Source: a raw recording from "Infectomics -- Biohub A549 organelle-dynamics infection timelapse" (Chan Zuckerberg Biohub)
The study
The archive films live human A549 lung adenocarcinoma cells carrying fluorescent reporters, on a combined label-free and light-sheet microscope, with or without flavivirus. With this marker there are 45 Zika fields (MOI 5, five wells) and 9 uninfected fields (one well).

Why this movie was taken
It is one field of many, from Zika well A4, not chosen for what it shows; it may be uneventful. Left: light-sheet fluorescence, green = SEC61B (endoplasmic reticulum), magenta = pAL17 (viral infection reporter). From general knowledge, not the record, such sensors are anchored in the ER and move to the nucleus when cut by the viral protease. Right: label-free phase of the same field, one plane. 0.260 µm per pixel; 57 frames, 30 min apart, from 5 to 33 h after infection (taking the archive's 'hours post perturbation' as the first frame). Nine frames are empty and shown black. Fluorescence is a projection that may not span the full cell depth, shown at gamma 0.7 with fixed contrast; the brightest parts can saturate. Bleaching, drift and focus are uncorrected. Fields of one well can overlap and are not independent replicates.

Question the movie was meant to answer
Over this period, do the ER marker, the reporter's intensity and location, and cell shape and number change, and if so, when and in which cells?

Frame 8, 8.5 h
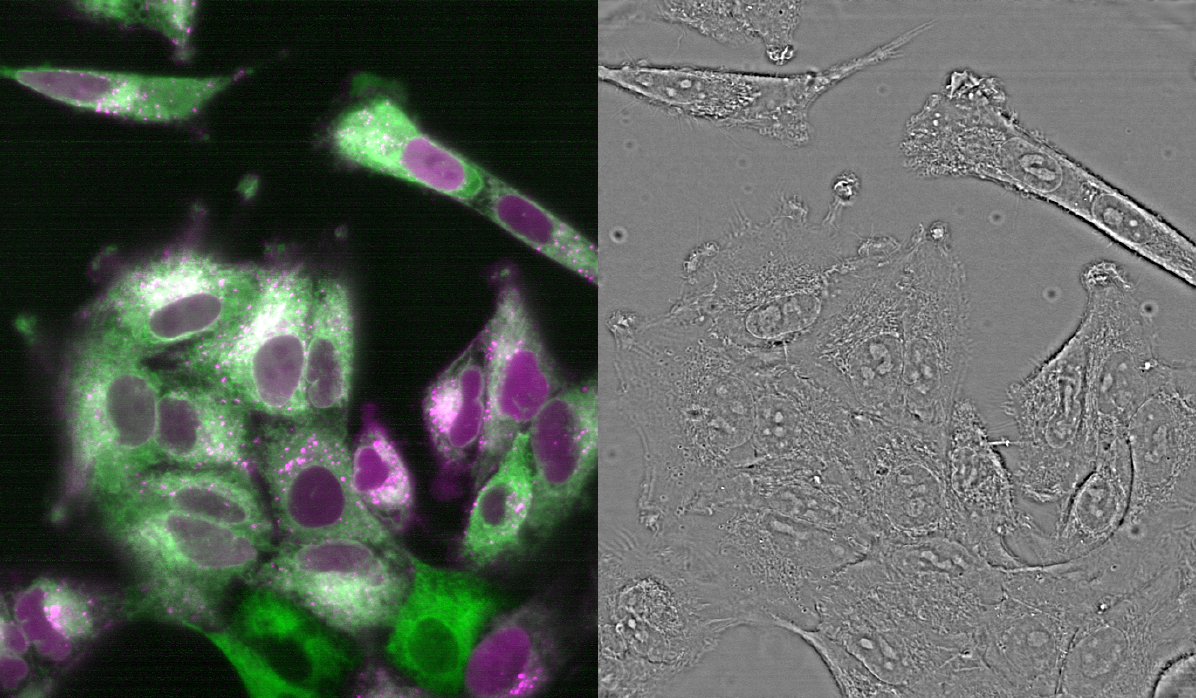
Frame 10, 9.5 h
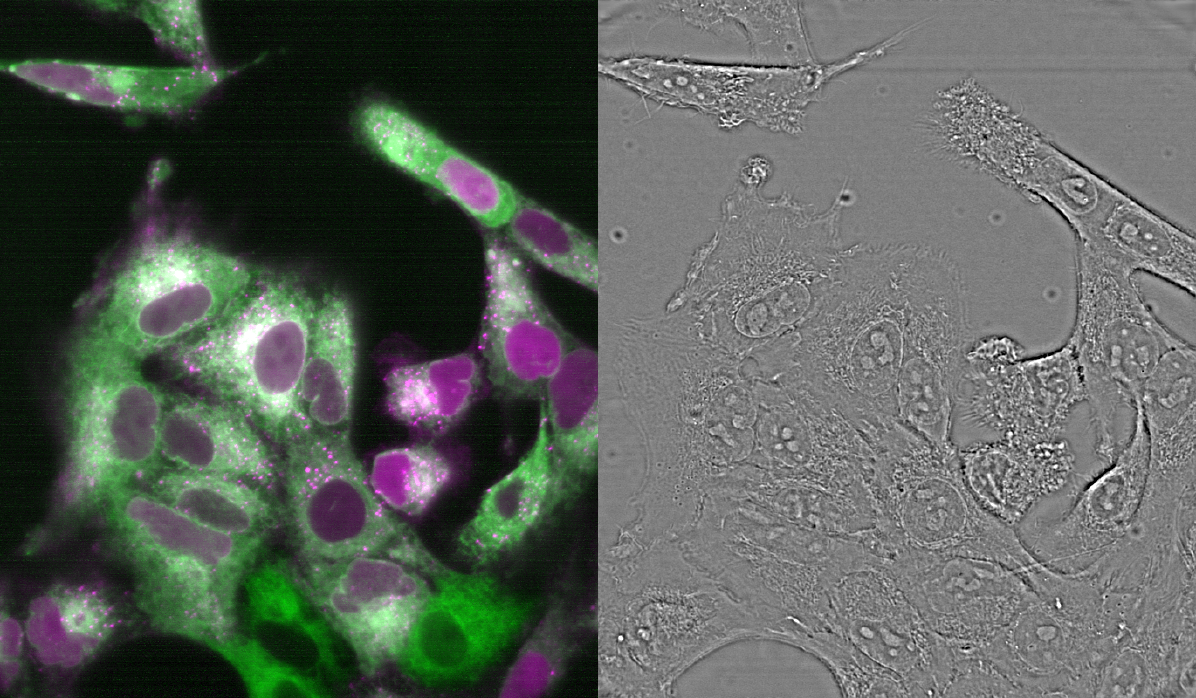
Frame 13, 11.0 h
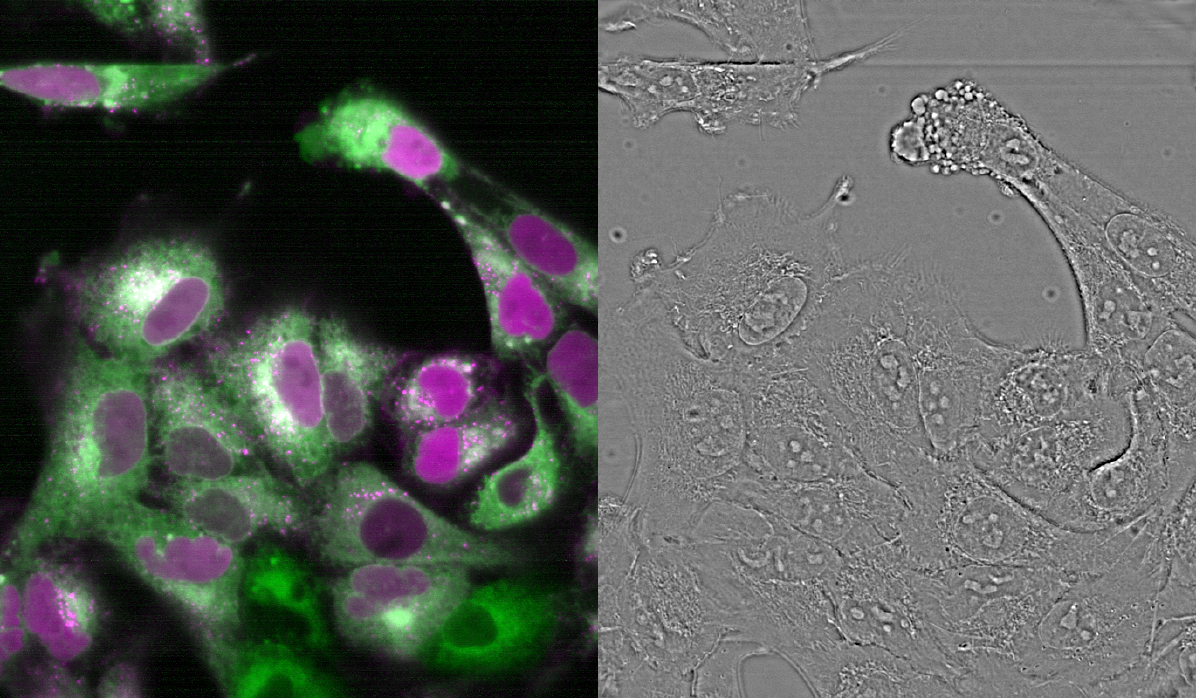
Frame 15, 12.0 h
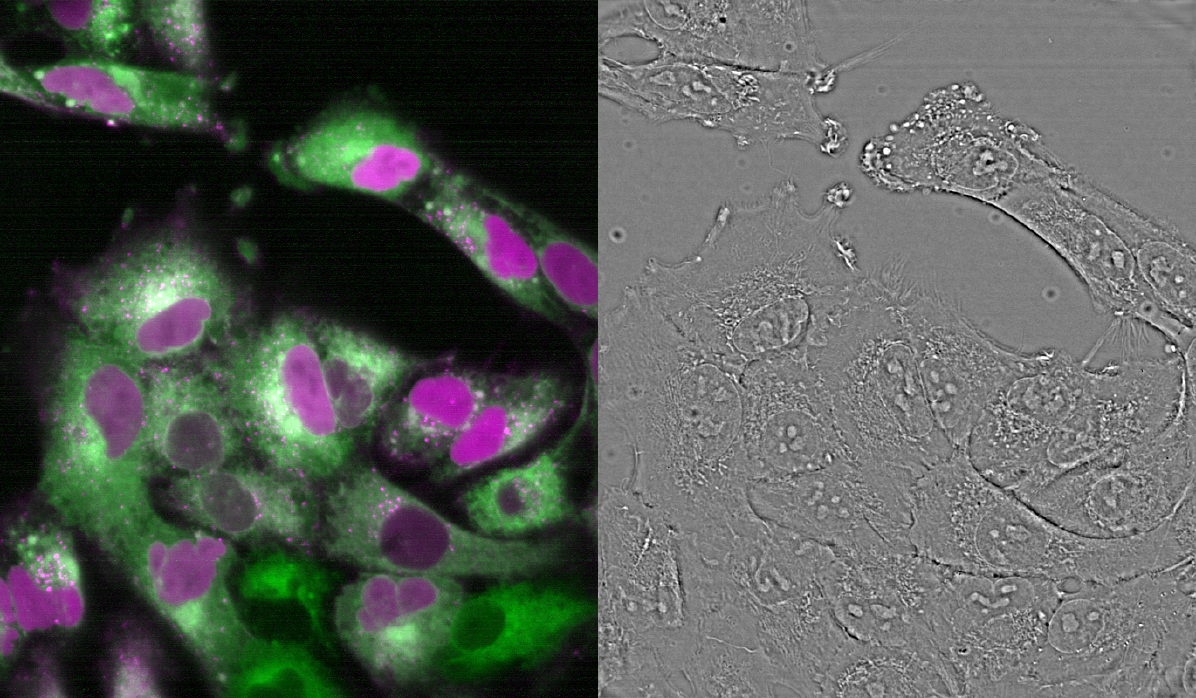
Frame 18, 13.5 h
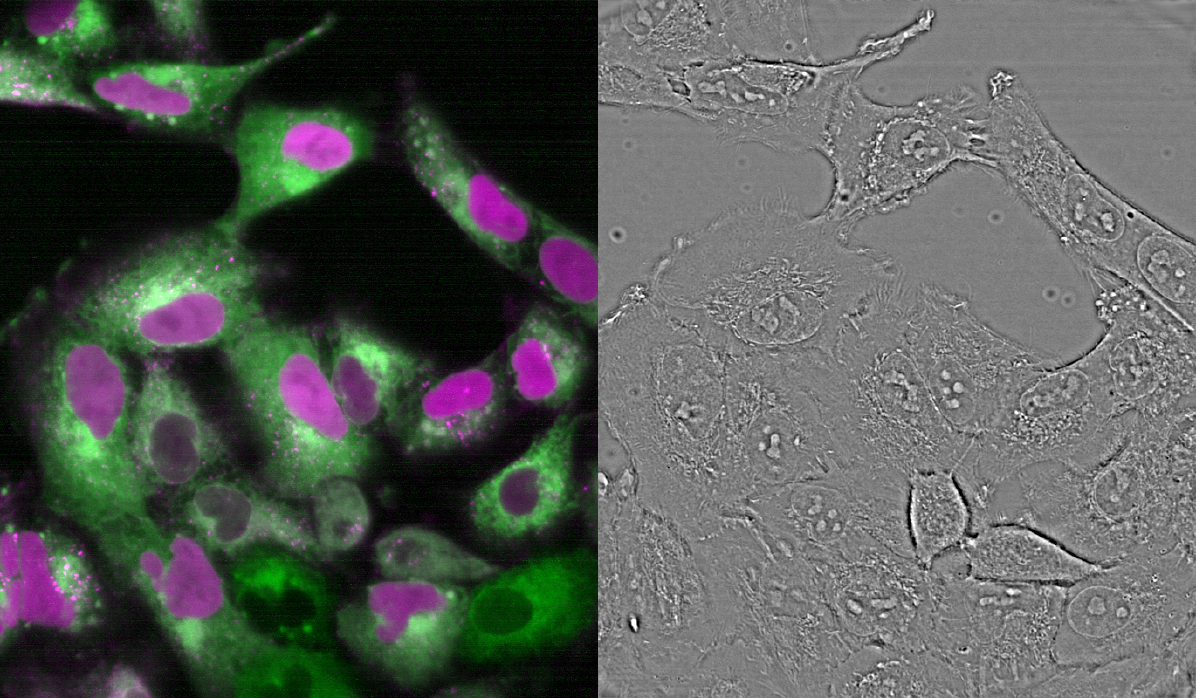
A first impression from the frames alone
SEC61B changes from a granular network to a smooth haze close to reporter relocation, at very different clock times in different cells. Seen: in three undivided cells SEC61B loses its reticular or granular texture within about 1-2 h, close to when pAL17 passes from cytoplasm to nucleus. This occurs near 9.5 h, 13 h and 23.5 h, so a field-wide focus or bleaching change is unlikely, and neighbours stay reticular in the same frames. The texture does not visibly return. Inference: a cell-intrinsic switch in ER organisation (dense sheets, very fine tubules or loss of tubule structure) may follow the protease signal. A different possibility is that the SEC61B tag is displaced or clipped and becomes partly soluble. Some cells, such as the uppermost cluster cell before its mitosis, concentrate reporter in the nucleus without this smoothing, so relocation alone is not sufficient. The notes mention it in two cells but do not treat it as a repeated, time-locked event.

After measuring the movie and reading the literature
A few infected cells lose their ER mesh
In three hand-picked Zika-infected cells the fluorescent ER mesh blurred into an even haze hours after the infection sensor entered the nucleus, but only 3 of 31 measurable infected cell tracks lost that much texture, no more than among uninfected cells.

First, what speaks against the finding. If ER smoothing accompanied sensor relocation it should recur in relocating cells and be rarer in uninfected ones. It does not. Perinuclear texture fell below 60% in 3 of 31 Zika tracks and in 8 of 64 uninfected windows. Two of those three cells were picked beforehand because they smooth; the rest give 1 of 29. At cell edges, less affected by thickness, it was 3 of 32 against 4 of 49, and texture rose in 17 of 32 Zika tracks. The reader's repeated, time-linked event is therefore not supported as a rule.

What remains is three cells in one movie. In green-only crops the SEC61B mesh of the former tip cell, the right-hand cluster cell and the long-dim cell turns into an even haze while neighbours stay reticular. Texture falls from 20 to 3 in the tip cell (10-14 h), from 7.6 to 3.2 in the right-hand cell (11.5-13.5 h) and from 17 to 4 in the long-dim cell (21-24.5 h). The reporter's nuclear/cytoplasmic ratio passes 2 at about 7.5, 11-11.5 and 20.5-21 h. Haze thus follows relocation by 1.5-3 h in two cells and 4-6 h in the tip cell, whose stated 9.5 h is too early. The link is loose: the right-hand cell was losing texture beforehand, and the long-dim track had low readings hours earlier. Texture readings later rise in two of three cells, perhaps through neighbours. Ring green held in the right-hand cell, rose in the long-dim cell and fell about a fifth late in the tip cell, so fading is an unlikely sole cause.

The cause is untested. My preferred reading is that virus-rearranged ER gathers beside the nucleus and leaves a remainder too fine to resolve. Compact perinuclear SEC61B bodies are visible in all four Zika movies and were not noticed in the uninfected frames viewed, but I did not count them. Blur remains a serious rival: the projection may miss part of the cell depth, and a cell shifting relative to it could lose its mesh alone. A released tag is less likely because nuclei stay darker than cytoplasm, yet one cell gains some nuclear green.

There is only a record, no paper. The nearest known work, PMC10754076, shows Zika concentrating ER beside the nucleus; PMC7708840 and PMC9640912 cover a dense tubular matrix and protease-reporter timing. The passages read do not describe the haze. As it stands this is three striking cells, with one unconfirmed further case.

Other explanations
1. Optical blur: thickness, focus, crowding or the projection slab. For: uninfected cells lose as much texture; B2 and uninfected fields are soft; texture varied before relocation in two of three cells; the tip cell changes shape as it smooths. Against: sharp neighbours in the same frames; edges of the spread tip and long-dim cells look smooth. Without z-stacks it is not excluded. About 30%.
2. SEC61B tag released or mis-inserted, becoming cytosolic. For: haze fills the cell to its edge; long-dim nuclear/ring green rises from about 0.31 to 0.43 (may be overlying light or crosstalk). Against: the nucleus stays darker than cytoplasm in all three; right 0.56 to 0.46; tip to about 0.5, but its earlier values are erratic (0.58-0.95) with saturated ring pixels. A nucleus-excluded product is not excluded. About 15%.
3. Fading or lower signal alone. Ring green held in right and rose in long-dim; in tip it fell about a fifth by 14 h, after most texture was lost. About 4%.
4. Reporter bleed-through. The relocated reporter is nuclear and the haze cytoplasmic. About 1%.

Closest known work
Nearest: PMC10754076 (opened, passages): live SIM of Zika-infected cells with an ER marker; ER clusters grow, merge and converge beside the nucleus, concentrating about 50% of ER. Same: perinuclear bright ER body. Differs: the passages read do not describe the remaining ER becoming a haze, or alignment to a protease sensor.
PMC7708840 (opened, passages): STED of fixed U87 cells with Sec61beta-GFP; Zika induces a dense central tubular matrix. Differs: fixed, 48 h, central ER.
PMC9640912 (opened, passages): protease reporter with luminal ER marker, dengue, live U2OS; relocation from about 8 h correlates with perinuclear ER intensity. Differs: intensity, not texture.
PMC12336820, PMC7161947, PMC6971992: not opened (search openings only).
Left as new: only the haze in three cells, cause untested.

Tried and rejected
Tests needed: texture aligned to relocation against uninfected cells was run and came out against the general claim. Z-stacks or super-resolution, FRAP, a luminal marker and protease inhibition cannot be run on these movies. Visual checking of each uninfected texture loss and of the B2 case was not completed; tool calls are used up.
First texture measure was noise-dominated and replaced. First alignment was affected by bright bodies, so they were masked, then repeated at cell edges. The measure does find the visible right and long-dim cases.
Projection and excerpting: the projection may miss part of the cell depth, and reduced size, 8-bit range, gamma, saturation and video compression can all erase fine mesh. They act field-wide, so they do not alone explain single-cell changes, but a cell moving relative to the slab could. Not excluded.
Limits: incomplete nuclei, broken tracks, neighbours in rings, one uninfected well; bright bodies judged by eye, not counted.

